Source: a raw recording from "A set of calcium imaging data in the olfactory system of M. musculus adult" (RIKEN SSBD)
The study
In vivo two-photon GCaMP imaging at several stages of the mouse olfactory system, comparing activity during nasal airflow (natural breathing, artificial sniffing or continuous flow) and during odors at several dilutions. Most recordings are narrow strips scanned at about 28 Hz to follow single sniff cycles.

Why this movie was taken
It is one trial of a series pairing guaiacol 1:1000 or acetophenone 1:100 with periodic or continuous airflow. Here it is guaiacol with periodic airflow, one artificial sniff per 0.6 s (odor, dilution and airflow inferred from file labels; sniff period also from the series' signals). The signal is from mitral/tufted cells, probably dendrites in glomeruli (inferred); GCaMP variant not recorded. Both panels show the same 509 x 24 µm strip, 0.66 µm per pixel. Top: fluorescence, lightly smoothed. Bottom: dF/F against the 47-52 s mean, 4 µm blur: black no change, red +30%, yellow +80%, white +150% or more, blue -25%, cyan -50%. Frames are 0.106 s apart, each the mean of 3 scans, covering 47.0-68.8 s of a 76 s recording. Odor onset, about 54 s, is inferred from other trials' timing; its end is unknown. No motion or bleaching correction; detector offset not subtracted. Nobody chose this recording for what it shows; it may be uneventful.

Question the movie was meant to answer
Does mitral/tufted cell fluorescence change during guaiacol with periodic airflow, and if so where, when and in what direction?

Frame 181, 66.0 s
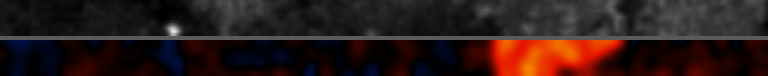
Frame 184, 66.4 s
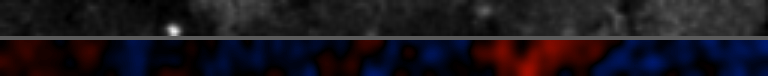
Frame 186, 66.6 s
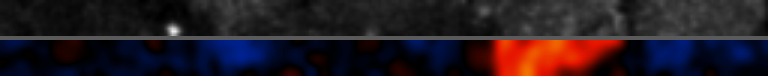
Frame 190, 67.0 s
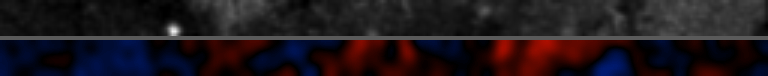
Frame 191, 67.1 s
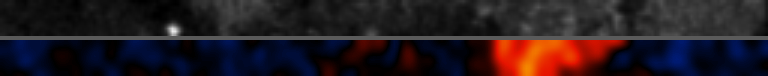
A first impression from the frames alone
Sniff-timed bursts grow in one glomerulus seconds after its odor response has ended. Seen: after the main response ends near 61 s, this zone's pulses shrink until about 64.3 s. They then grow over successive sniffs to 16%, 36%, 46%, 57%, 72% and 84% average dF/F, returning to 10-19% between bursts, so calcium summation adds little. The neighbouring wide zone and far neuropil do not join. Notes on other trials report the same growth in a second guaiacol periodic-airflow trial, slow irregular waves with continuous flow, and no such bursts after acetophenone. Inference: guaiacol leaves a state that air pulses convert into growing bursts. A clearing odor residue should weaken instead. Recovery of adapted or blocked receptors while odor persists, rising external tufted cell excitability, or renewed odor release are candidates. A non-monotonic after-response set by odor and airflow together is not explained by the background.

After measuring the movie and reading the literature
Sniff responses regrow in one glomerulus after guaiacol
Several seconds after a strong response to the odor guaiacol has faded, one odor-processing unit in one mouse's brain starts pulsing again with each artificial sniff, more strongly each time, while its neighbours do not.

During guaiacol two adjacent zones, Z and Wide, light up together and fade after about 61 s. Z's sniff pulses shrink to airflow-only size within about 2 s. From about 64.5 s they regrow, sniff after sniff, to about five times the starting swing and a quarter of the odor response by 68.5 s. This happened in 2 of 2 guaiacol periodic trials and 0 of 3 acetophenone trials, although acetophenone also drives Z strongly. In the single guaiacol trial with continuous flow, Z rises late without sniff locking, mostly in the last 1.2 s. All come from one strip, apparently one mouse.

The bursts fill Z's own odor footprint while neighbouring neuropil keeps an unchanged ripple. The landmark barely moves and nothing is saturated. Averaging three scans cannot imitate it: none of 5000 simulated constant trains grew in such order. The movie is an excerpt, so how the growth ends is unknown.

The cause is untested. There is no concentration trace, axon signal, odor-free trial or clean-air switch. The first reader argued that a clearing residue should weaken. My model agrees for one exponential residue with exponential recovery, which cannot dip and then rise. A fast washout plus a nearly constant slow residue, combined with recovering sensitivity, does fit, but with 8 parameters for 12 points it shows only that the account is possible. Published text says receptor neurons recover substantially within 6 s (PMC8474650), whereas recovery after 30 s of odor takes minutes (PMC4585128). I still rank lingering odor with recovering sensitivity first, at 45%.

Several results count against it. Wide, strongly guaiacol-responsive, stays flat. Z leads Wide at onset for acetophenone as much as for guaiacol, so that lead is no evidence of special guaiacol sensitivity. The bursts fall at Z's airflow phase, about 0.05 s after its strong-odor phase, which suits a bulb circuit state answering clean air (25%), though weak odor could be late too. Wide loses most of its airflow ripple after guaiacol, but partly after acetophenone as well.

The probable source, Iwata 2017, was not available and may plot these traces. The nearest paper opened, PMC13066794, reports persistent odor-specific OFF activity, inverted relative to the odor response. What remains new is regrowth, sniff by sniff, in a glomerulus the odor had strongly excited. A photoionization trace, the remaining 7 s of each recording, and a clean-air line after offset would decide.

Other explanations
1. Bulb circuit state (about 25%): excitability or release from inhibition overshoots, and airflow input evokes growing bursts. For: bursts within 0.03 s of Z's airflow phase and 0.05-0.06 s after its strong-odor phase (2 of 2 trials); a free recovery course needs no residue. Against: strong acetophenone drive gives none in 3 of 3 trials; a weak odor could also arrive late, so phase does not decide.

2. Receptor neurons sensitised, or leaving depolarisation block, with guaiacol still bound (about 15%). For: odor specific. Against: no direct evidence; no axon signal examined. Hard to separate from a slow residue.

3. Renewed odor release or leak (about 10%). For: similar timing in 2 of 2 periodic trials. Against: Wide at or slightly below baseline at the late peaks; only a very low concentration could spare it. Without a concentration trace it is not excluded.

4. Motion, focus, bleaching, saturation, spliced frames, or averaging and sampling (under 3%): rejected.

About 2% other.

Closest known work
Nearest opened: PMC13066794 (passages), post-odor dynamics in mice and locusts. Same: odor-specific activity in mouse mitral/tufted glomerular dendrites long after offset. Differs: awake mice, 5 s odors, and OFF patterns inverted relative to ON, whereas Z is strongly excited in both. Left as new: sniff-by-sniff regrowth in a glomerulus that was strongly excited, not seen in the passages read.

PMC8474650 (passages): mitral/tufted adaptation; states substantial receptor-neuron recovery with a 6 s gap.

PMC4585128 (passages): 30 s odor reduces glomerular responses for minutes, attributed to the periphery. This recovery is slower than the growth here and counts somewhat against fast peripheral recovery, though the odor lasted much longer.

PMC3578271 (passages): OFF-responding juxtaglomerular neurons, transient at offset, not growing.

PMC5719977 (passages): history-dependent mitral responses; cites Patterson 2013 odor afterimage (PMC3761593), which could not be opened.

PMC13116878 (passages): airflow shapes basal glomerular activity; cites Iwata 2017.

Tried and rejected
Motion or focus: rejected. Averaging or sampling beat: 0 of 5000 simulated constant trains gave such ordered growth. Calcium build-up alone: swings grow as well as peaks. Stronger sniffs overall: neuropil ripple does not grow. Single residue with exponential recovery: fails. Z's onset lead as evidence of guaiacol sensitivity: withdrawn, because acetophenone shows it too. Burst phase: not decisive. Airflow footprint: too noisy (correlations 0.2-0.63).

